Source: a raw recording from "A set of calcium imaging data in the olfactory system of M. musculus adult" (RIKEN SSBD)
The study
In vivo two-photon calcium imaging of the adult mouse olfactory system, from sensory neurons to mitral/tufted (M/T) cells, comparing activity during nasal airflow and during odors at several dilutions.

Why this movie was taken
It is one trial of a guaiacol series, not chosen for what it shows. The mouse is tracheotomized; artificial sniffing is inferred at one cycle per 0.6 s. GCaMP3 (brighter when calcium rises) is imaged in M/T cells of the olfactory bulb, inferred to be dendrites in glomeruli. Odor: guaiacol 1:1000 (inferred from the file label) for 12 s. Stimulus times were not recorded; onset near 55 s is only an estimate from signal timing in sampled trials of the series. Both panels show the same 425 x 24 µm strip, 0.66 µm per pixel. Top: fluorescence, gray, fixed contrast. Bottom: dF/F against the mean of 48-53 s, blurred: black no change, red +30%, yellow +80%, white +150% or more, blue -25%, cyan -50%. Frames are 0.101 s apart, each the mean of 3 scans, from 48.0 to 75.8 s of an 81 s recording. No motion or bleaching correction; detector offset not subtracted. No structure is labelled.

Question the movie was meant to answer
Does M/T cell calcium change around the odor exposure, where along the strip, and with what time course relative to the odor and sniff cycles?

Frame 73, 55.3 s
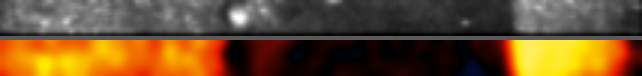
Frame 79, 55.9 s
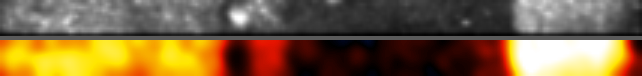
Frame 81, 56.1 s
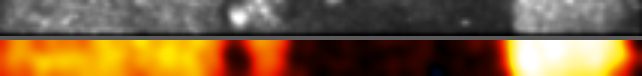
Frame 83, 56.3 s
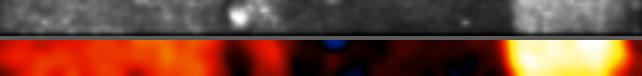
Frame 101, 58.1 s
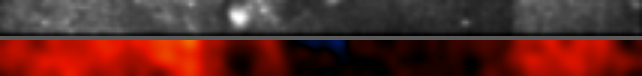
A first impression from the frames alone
The most strongly excited site falls into long suppression during the odor, then returns as growing sniff-locked pulses. Seen: calcium reaches about 150% near 55.6 s, is about 25% at 58.1 s, is below baseline by 59.1 s, and stays 15-20% down and nearly unmodulated through 67-69 s. It then regains a sniff rhythm near 71 s and reaches 65-75% by 75.8 s. By the notes, three repeat trials show the same order. Known: suppressed M/T calcium usually accompanies reduced glutamate input (PMC8059884). Inference: high-affinity sensory axons adapt or enter depolarization block, then fire again as concentration falls. Feedforward inhibition followed by rebound is the main rival. If input loss is the cause, the site reports odor onset and clearance and is silent in the middle of the exposure.

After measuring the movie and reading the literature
Most odor-excited site goes nearly silent during odor
In four of four trials of one mouse, the patch of smell-processing dendrites that reacts most strongly to guaiacol falls to a nearly flat floor within about 3-5 seconds, stays there until after the odor ends, and then restarts with growing, sniff-locked pulses; the cause is untested.

The tests that would settle the cause (weaker dilutions, axon or glutamate imaging, GABA block) cannot be run on these movies. What follows is one probable glomerulus, in one mouse, over four trials at one dilution.

When guaiacol arrives, this patch of output-neuron dendrites gives the strongest response in the strip, 212-309% (4 of 4). It then collapses below its baseline mean about 3-5 s after onset and returns only after the odor, rising clearly 2.7-3.6 s after the presumed odor end and growing to cycle means of 54-121%. The fall is -24 to -28% in three trials but only -6% in trial 10, where it never passes the pre-odor sniff troughs. The site is nearly, not wholly, silent: a rhythm of about 1% remains, similar to that in tissue just outside it.

The background-subtracted floor is almost the same in all four trials, while the starting level differs. I read the dip as loss of resting activity: less to lose, less dip. Sniffing did not stop, because two other sites keep the rhythm. Drift, dark tissue and frame checks offer no artefact large enough. Averaging three scans per frame limits phase precision but cannot create a long floor.

Two phase features repeat in 4 of 4 trials. During the collapse, the remaining ripple is half a cycle from the odor-driven left patch, for three detrending orders and in three parts of the patch; smooth decay alone yields none. It spans only about three cycles, and a dip cannot be told from a delayed peak. Later, the returned pulses are 0.19-0.27 cycle earlier than before odor (clock error up to 0.07). The left patch, almost without rhythm before odor, still pulses at the end, so I infer lingering odor and a response to a lower dose.

Loss of sensory drive at high dose is my best guess (about 50%). It fits the loss of both odor and airflow signals, the reported match of M/T and glutamate suppression and Na+ channel inactivation in receptor neurons. Bulbar inhibition is close behind (about 38%): complex dynamics have been reported in output but not input glomeruli, and the mid site falls as this patch returns, though weakly in trial 10. The left patch is an unlikely source, since both rise together after odor.

The nearest paper I opened, PMC8474650, already reports on-and-off output glomeruli (28 of 500). What may be new is the within-sniff phase sequence and the delay after odor. The presumed source paper and Lecoq et al. 2009 could not be opened, so novelty is provisional.

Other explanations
1. Bulbar inhibition with release after odor: about 38%. SEEN, for: after odor the mid site falls while the patch rises (cycle-mean correlation -0.66/-0.55/-0.56/-0.16; weak in trial 10). Literature, for: on-plus-off output glomeruli 28/500 (PMC8474650); inhibition models make sensitive glomeruli non-monotonic (PMC11908152); M/T suppression persists under GABA-B block (PMC8578712). SEEN, against the left patch as source: its rhythm drops 22-23% to 12-15% at odor end without prompt release, then both rise together (correlation 0.92-0.97, 4 of 4). Unseen sources remain possible, and shared drive could hide an interaction.
2. Second valve or flow event after 67 s: about 5%, not excluded, since no stimulus trace exists; the joint left/right rise would fit it.
3. M/T depolarization block or indicator saturation: about 4%; calcium falls low instead of staying high.
4. Motion, focus, bleaching, splice, sniff failure: about 3% together; drift about 1.3 um, dark tissue +1 to +6%, recovery, other sites rhythmic.
5. Averaging or excerpting: each frame averages 3 scans (0.1 s, six frames per cycle), which smooths pulses but cannot create a multi-second floor, and it acts equally on other sites. It limits phase to roughly a tenth of a cycle. The excerpt starts at 48 s and ends at 75.8 s, so slow pre-odor drift and the final course are unseen. A single optical plane, no projection. Unsubtracted detector offset makes dF/F percentages uncertain, but not the order or phase.

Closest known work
NEAREST OPENED: PMC8474650 (passages): 62/500 output glomeruli with complex dynamics, 28/500 with on and off responses, not seen in inputs. Same: on response, decline, off-type return. Left as new, provisionally: the sniff-by-sniff phase sequence and the 2.7-3.6 s gap after odor, in one glomerulus.
PMC8059884 (opened, passages): biphasic glutamate in 26/748 pairs; more adaptation in the most sensitive glomerulus and less inhalation coupling at high concentration. Differs: odors of a few seconds, no late growing return in the passages read.
PMC11908152 (opened, passages): sensitive M/T glomeruli non-monotonic with concentration, attributed to inhibition and not to rapid adaptation. Differs: across concentrations, not within a trial.
PMC5719977 (opened, passages): mitral cells adapt to about 50% over 15 s. Differs: partial, on average.
PMC4585128 (opened, passages): habituation after 30 s odor is peripheral. Differs: tested after the odor, recovery over minutes.
PMC8578712 (opened, passages): M/T suppression persists under GABA-B block.
PMC6045664 (opened, passages): receptor-neuron Na+ channel inactivation. Differs: mechanism in axons.
PMC6397952 (opened, passages): M/T cells selective for concentration increments or decrements. Differs: single-sniff steps.
PMC7335155 (opened, passages): receptor-neuron antagonism; different question.
PMC6666444 (Lecoq et al. 2009, 'Peripheral adaptation codes for high odor concentration in glomeruli'): not available, title only, possibly closer than any above.

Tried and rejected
Rejected by measurement: sniff failure, motion, bleaching, splice and saturation; the collapse ripple as a detrending effect; late pulses as simple recovery of the pre-odor rhythm (larger and earlier); the visible left patch as the proportional source of inhibition.
Withdrawn or narrowed: 'silent' is now nearly silent (about 1% rhythm); the first reader's '15-20% down' is -24 to -28% in 3 trials and -6% in 1; 'reports clearance' is not supported, since odor seems to persist at the end; my first report's returned-pulse phase 0.90-0.98 is corrected to 0.87-0.98. Pre-odor phase relative to the left patch was not used, because that patch has no usable rhythm then.
Also against a special status for this patch: the mid site's rhythm also advances, by 0.12-0.14 cycle, during odor.
Not testable here: dilution dependence, other odors, blanks, axons, glutamate, drugs.

